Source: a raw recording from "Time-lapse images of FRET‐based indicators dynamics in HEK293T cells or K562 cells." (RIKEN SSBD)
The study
Clustered protocadherins are cell-surface adhesion proteins involved in neuronal self-recognition. Two separately transfected human HEK293T populations, one carrying a FRET donor and the other an acceptor in the protocadherin ectodomain, were mixed and imaged live 24 h later to test binding between cells.

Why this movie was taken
It is one of a set of one-minute close-ups comparing original with optimized linkers and matched with mismatched protocadherin pairs. Here the donor cells express a mouse γB2γA3 chimera (γB2 with EC2-EC3 from γA3) with mTurquoise2 in EC1; the acceptor cells express γB2 with Venus in EC5. Both lack the intracellular domain and have optimized linkers. Top, cyan: donor, 405 nm excitation. Bottom, yellow: acceptor excited directly at 515 nm, not a FRET channel. Both panels show the same 27.6 x 7.2 µm field in one confocal plane; 60 frames, about 1.04 s apart. Between frames 10 (9.5 s) and 11 (10.6 s), a 515 nm pulse was aimed at an undrawn 2.8 µm circle, about 69% from the left and 62% from the top of each panel. Lightly smoothed, fixed contrast per channel, no drift or fading correction.

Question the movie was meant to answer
Does donor brightness in the targeted circle change after the pulse, compared with the rest of the contact, and how does each channel behave afterwards?

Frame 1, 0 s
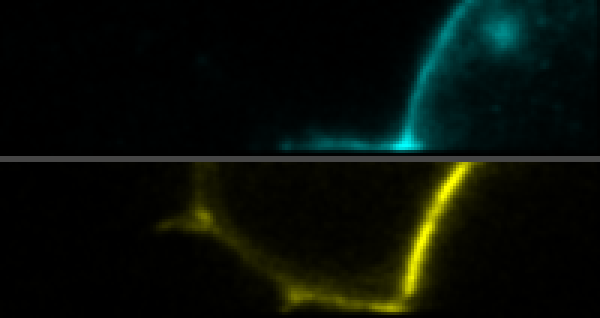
The system is a contact between two HEK293T cells, each displaying an engineered protocadherin. In structures of clustered protocadherins, partners from opposing cells bind antiparallel through EC1 to EC4, with EC1 facing EC4 and EC2 facing EC3. Binding should therefore bring the donor's EC1 mTurquoise2 near the acceptor's EC5 Venus, allowing FRET to quench the donor. Here EC1 and EC4 match, but the donor's EC2-EC3 come from γA3, so binding is expected to be weak or absent. Destroying Venus locally will test this: if FRET is occurring, mTurquoise2 should brighten where Venus is lost.

The pulse has not yet come. The acceptor cell is outlined by Venus on its membrane, while the neighbouring donor cell also holds mTurquoise2 internally, with one bright spot that is probably protein in the secretory or endocytic pathway. Both proteins lie along their shared curved border, where Venus is much stronger than on the acceptor cell's far edge. That could reflect trapping by residual binding, but a steeper or folded membrane could also produce it. A second mTurquoise2 stretch follows the acceptor cell's lower edge, where Venus stays weaker, and mTurquoise2 peaks at the corner joining the two. Overlap shows that the membranes are close at optical resolution; it does not show FRET.

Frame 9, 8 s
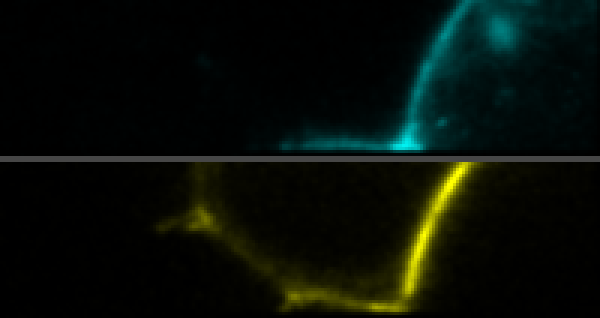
Before the pulse, the contact holds a nearly steady baseline while the donor cell moves protein about inside. Venus and mTurquoise2 keep nearly the same distribution along the curved border, and neither cell's edge advances or retracts. Venus slips by about 5% in the stretch to be targeted, as repeated scanning would bleach it, while mTurquoise2 only flickers by about 2%. Over these eight seconds any binding, delivery or removal at the contact is either balanced or too slow to see, so stability alone does not reveal whether the mismatched pair binds.

Inside the donor cell, small mTurquoise2 spots appear and shift from second to second: one beside the contact at 3–4 s, one deeper from 4 to 7 s, and one near the bright corner at 7–8 s. They are probably transport vesicles or endosomes passing through the confocal plane; their identity, and whether the two near the membrane are the same one, cannot be told. The larger internal spot stays put. Because vesicles pass so near the target, a brief donor rise there need not mean FRET release.

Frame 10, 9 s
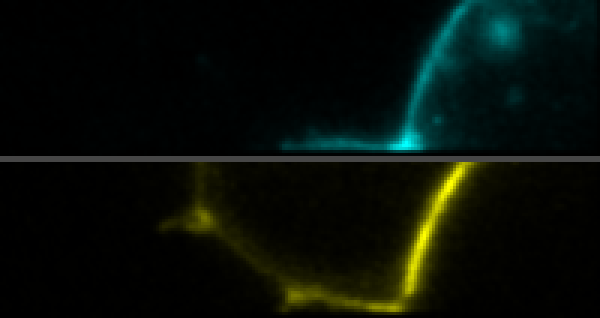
The contact is still at its pre-pulse baseline, while the donor cell keeps moving mTurquoise2-tagged protein just behind it. Venus remains continuous along the curved border, including the stretch about to be targeted. Its slight unevenness is within frame-to-frame flicker, so there is no sign yet of acceptor loss or of membrane separation. mTurquoise2 on the same border is also essentially unchanged.

Inside the donor cell, the small spot near the bright corner persists, fainter and only about 0.2 µm from its last position, as expected for a vesicle that is tethered or moving slowly. A deeper spot becomes clearer, and a diffuse patch appears against the inner side of the contact farther up. These are probably carriers or endosomes shifting into focus; a single frame cannot show delivery to the membrane. The corner spot lies near the edge of the target circle, so any donor rise must be judged on the membrane itself.

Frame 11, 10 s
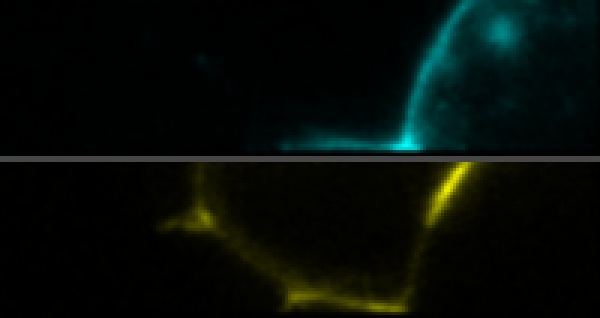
The 515 nm pulse has destroyed about 90% of the acceptor's fluorescence along the lower part of the contact: Venus drops to a faint line there but stays strong farther up, although the nearest part of that upper contact also loses a quarter or more. mTurquoise2 still runs unbroken through the same stretch, so the contact has not opened; the Venus proteins are probably still present but dark. The steep upper limit of the loss shows that little unbleached Venus has spread in from the bright neighbouring membrane so far.

The donor shows no clear step. mTurquoise2 on the bleached membrane is 3–4% above its earlier mean, against frame-to-frame flicker of about 2%; in two matched γB2 pairs filmed the same way it jumps by about 22% and 52% in the first image after the pulse. That fits little FRET and weak or absent binding of the mismatched EC2-EC3 domains, although bound pairs with poorly placed fluorophores would look similar. Inside the donor cell, the spot last seen near the corner is replaced by a fainter one about 0.6 µm farther along the contact, probably the same vesicle moving away from the corner.

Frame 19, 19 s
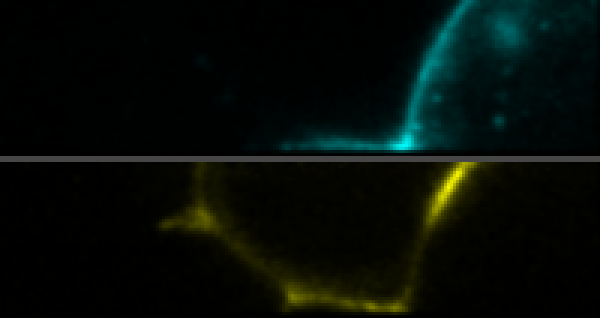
Venus-tagged acceptor is only beginning to spread from the bright upper contact into the bleached stretch. The upper limit has softened, with weak signal reaching 0.1–0.2 µm farther down, while the middle and lower parts stay near a tenth of their starting level. Recovery at this edge fits sideways diffusion in the membrane better than delivery of new protein throughout. It is slow for a freely diffusing membrane protein, so the acceptor is probably held back by cis association, crowding, folding or residual trans binding.

mTurquoise2 on the bleached membrane averages about 5% above baseline, which leaves little room for FRET. Part of that is traffic: one bright spot lies on the bleached membrane itself and shifts along it toward the corner from 15 to 19 s, brightening the lower target by up to a quarter as it passes. A diffuse patch beside the upper limit, present since before the pulse, adds up to about 25% just outside the target and fades by about 19 s. Another spot, probably a vesicle, stays about 1 µm behind the contact or approaches it. A deeper one sharpens at 15–16 s, dims, and one is bright again nearby at 19 s, while the large internal spot becomes dimmer and more diffuse. These changes suggest trafficking and focus shifts, not donor release.

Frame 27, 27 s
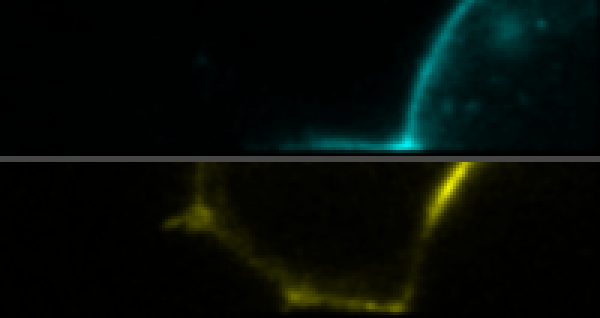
The acceptor is still exchanging only slowly along the contact: about 17 s after the pulse, Venus remains dim through most of the bleached stretch, and the softened upper limit has advanced little, if at all, since 19 s. Fast, free diffusion would probably have filled more of this short gap, so restricted mobility remains likely. Slow exchange alone cannot identify trans binding as the restraint, because cis association, crowding or folding could also slow the protein.

mTurquoise2 on the membrane that lost Venus stays about 5% above its starting level while the upper contact sits about 3% below. That small difference allows little FRET, and is not specific for it: in live cells, yellow excitation light alone raised other cyan fluorescent proteins by 10–15% (PMC3072413). A compact mTurquoise2 spot near the corner at 22 s merges with the membrane signal or disappears by 24 s, so it is not sustained dequenching. Deeper in the donor cell, a probable vesicle moves roughly 1 µm toward the contact from 23 to 27 s, if the last, fainter spot is the same one. That pace would suit intermittent motor-driven transport. Another spot closer to the membrane only wanders, as if tethered or confined; neither visibly fuses.

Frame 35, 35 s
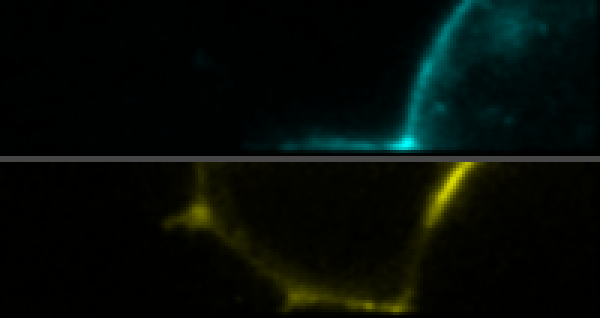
The acceptor pool along the contact is still far from mixing. About 25 s after the pulse, Venus remains faint through the bleached stretch, and its border with the bright upper contact has hardly moved since 27 s. After its early softening, this points to very slow exchange or a largely immobile fraction, though the cause of the restraint is still open. The upper Venus is slightly dimmer, but acceptor membrane away from the target fades too, so repeated scanning accounts for this better than outflow.

mTurquoise2 on the bleached membrane stays about 3% above its starting level, while the upper contact is now about 5% below. The widening gap comes mostly from the upper contact's loss, not from a new gain in the target, so little FRET remains the best reading.

Inside the donor cell, a probable vesicle about 1 µm behind the contact stays within roughly 0.4 µm throughout, as if tethered or confined, and does not visibly fuse. Deeper spots appear and fade as a pair around 31–32 s, with no clear net movement toward the membrane, so the earlier approach, if it was one vesicle, does not visibly continue.

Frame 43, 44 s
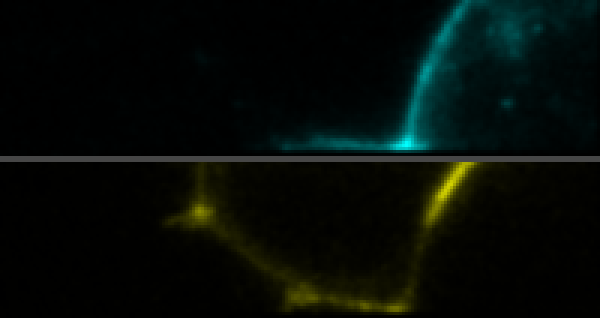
The donor cell now moves one of its probable carriers along the inside of the contact. The mTurquoise2 spot that looked tethered until 35 s travels about 1.3 µm by 40 s, parallel to the border and away from the corner, drawing closer to the membrane. By 43–44 s only a faint streak remains beside the upper contact. The directed run suggests motor-driven transport, so any earlier tethering was temporary; fusion and loss of focus cannot be told apart. A deeper spot flickers and drifts about 0.7 µm from 39 to 44 s, slightly away from the contact.

The acceptor's bleached stretch stays dim 34 s after the pulse, with no clear advance of its upper limit, so very slow exchange still holds. The mTurquoise2 there holds about 5% above its starting level with no new gain, consistent with little FRET. From 41 to 43 s the corner signal widens slightly into the donor side, more likely a local membrane or focus change at the field edge than dequenching, because the bleached border itself does not brighten further.

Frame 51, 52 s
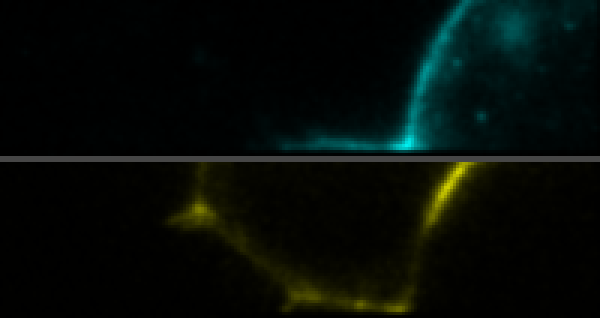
The bleached contact still shows very slow acceptor exchange: 42 s after the pulse, Venus remains faint through the target, and its boundary with the bright upper contact shows no clear advance since 44 s. A large share of this acceptor therefore looks immobile on this timescale, with the restraint still unidentified. mTurquoise2 on the same membrane is unchanged at about 5% above its starting level, while the contact above has lost about 7%, so the local readout continues to fit little FRET, but not proof that binding is absent.

The donor cell keeps its probable carriers moving. A deeper mTurquoise2 spot shifts about 1 µm toward the contact from 44 to 48 s, then lingers, fades at 51 s and reappears farther down, if it is the same one. Another stays about 1 µm behind the upper contact from 48 to 52 s, as if tethered or confined. It appears close to where the earlier carrier ended its run, so that one may have left focus rather than fused.

Along the acceptor cell's lower edge, outside the target, a small Venus spot that was already there continues to creep away from the corner, at roughly 15 nm/s. It could be a membrane fold or local cluster sliding along the edge.

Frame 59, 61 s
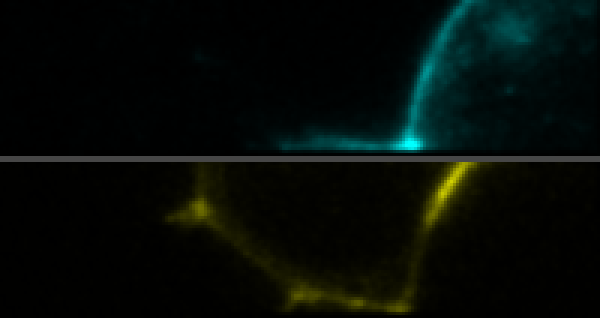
The acceptor is still replacing its bleached pool only slowly. By 51 s after the pulse, a thin Venus line runs through the target at about a tenth of its starting brightness. Because Venus elsewhere has faded by about a fifth, holding that level implies a small refill, from about 12% to 16% of the surrounding signal. This suggests a small mobile share and a large, slowly exchanging one, with the restraint still unidentified.

The mTurquoise2 on the bleached membrane is still about 5% above its starting level, with no late gain; the contact above has dimmed by about 10%. At the corner, the donor-side flank widens and brightens by up to a quarter from about 54 to 59 s, then partly subsides, while the corner as a whole only returns to about its pre-pulse brightness. That site lies just outside the estimated target and kept about half its Venus, so a local membrane, focus or protein change explains it better than dequenching. No large FRET release is seen, as expected for mismatched EC2-EC3, but without excluding weak binding.

In the donor cell, one probable vesicle stays confined behind the upper contact until about 58 s, then becomes diffuse. A deeper one drifts under 1 µm away from the corner by 57 s; at 58 s a spot, probably the same one, sits about 1 µm nearer the contact, then fades by 61 s without visible fusion.

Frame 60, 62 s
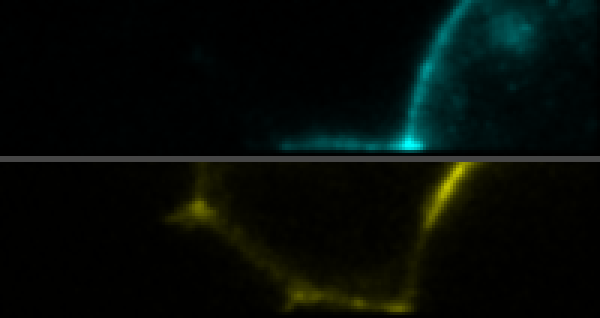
The contact does not visibly change in this last second, so it ends about 52 s after the pulse with the bleached acceptor pool still largely unreplaced. The Venus line through the target is again very faint and its boundary with the bright upper contact is unmoved. mTurquoise2 along the bleached membrane dips by about 4%, within its usual flicker, and the corner stays much as it was a second earlier. The local readout still fits little FRET, without excluding weak binding.

Inside the donor cell, one small mTurquoise2 spot, roughly 4 µm from the contact, moves about 0.2 µm and dims, as a confined vesicle near the focal plane might. The large internal compartment looks more compact and brighter, probably because it came back into focus, since a change in protein content that fast is unlikely.

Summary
Two HEK293T cells share a contact, where each displays an engineered protocadherin. Matched partners should bind antiparallel, bringing donor mTurquoise2 close enough to Venus for FRET; here the donor's γA3 EC2-EC3 should weaken or prevent binding. Until 9 s both proteins hold nearly steady along the contact, with Venus stronger there than on the acceptor cell's far edge. At 10 s the pulse has removed about 90% of Venus fluorescence from the lower contact, while the donor membrane stays continuous and shows no clear step. By 19 s the bleached zone's upper limit has softened by 0.1–0.2 µm, probably by sideways diffusion, but it then barely advances and the zone is still dim at 62 s. Much of the acceptor therefore exchanges slowly, for an unidentified reason. The upper contact's Venus loses about another fifth after the pulse, much like acceptor membrane elsewhere, so scanning loss is the likely cause. Throughout, mTurquoise2 spots, probably vesicles or endosomes, move, pause and vanish inside the donor cell, without visible fusion.

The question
Donor brightness in the target changes very little. It averages 3–6% above its pre-pulse level from the pulse to the end, against single-frame flicker of about 2%, while the upper contact slowly loses about 10%. Their ratio therefore rises by about 7% at first and 15% late, the later part mainly because the reference dims. In two matched γB2 pairs filmed the same way, the target jumps by about 22% and 52% in the first frame after the pulse; two other mismatched contacts show about 0% and 7%. The small rise here cannot be assigned to FRET: a donor spot crosses the target at 15–19 s, brightness drifts by similar amounts elsewhere on the contact, and yellow light alone can brighten cyan proteins (PMC3072413). Target Venus stays near a tenth of its starting level; corrected for fading, it recovers only from about 12% to 16%. The donor-side flank of the corner widens at 54–59 s, too late and outside the target. The movie excludes a release as large as the matched pairs show, which fits the mismatch, but weak or FRET-silent binding remains possible.

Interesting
1. The acceptor is enriched at a mismatched contact and exchanges slowly there: the bleached edge fits an effective diffusion below roughly 0.01 µm²/s. Two matched contacts recover just as little, so slow exchange does not report trans matching. Cis assembly, which purified γB2 ectodomains form (PMC5106212), crowding or membrane folding could explain it. The slow exchange is fairly secure; its cause is not. Test: compare recovery on contact and free membrane of the same cell, with cis-interface mutants and a membrane dye.

2. A probable donor carrier runs about 1.3 µm along the inside of the contact, at 35–40 s, after seeming tethered; a spot near the end of its run from 48 s may be the same one. A cytoplasmic motif sends γA3 to endolysosomes (PMC4660814), but this donor lacks its intracellular domain, so that domain may not be needed for such transport. Confidence is moderate, because focus shifts could mislead. Test: faster volume imaging, Rab markers and nocodazole.

3. A small Venus spot creeps along the acceptor cell's lower edge, away from the corner. It can be followed from about 13 s to the end, covering about 0.8 µm at a steady 15 nm/s, with no matching mTurquoise2 spot. It could be a fold or an acceptor cluster carried by slow membrane or cortical flow; the motion is secure, its nature is not. Test: image with a membrane dye and an actin marker at higher resolution.

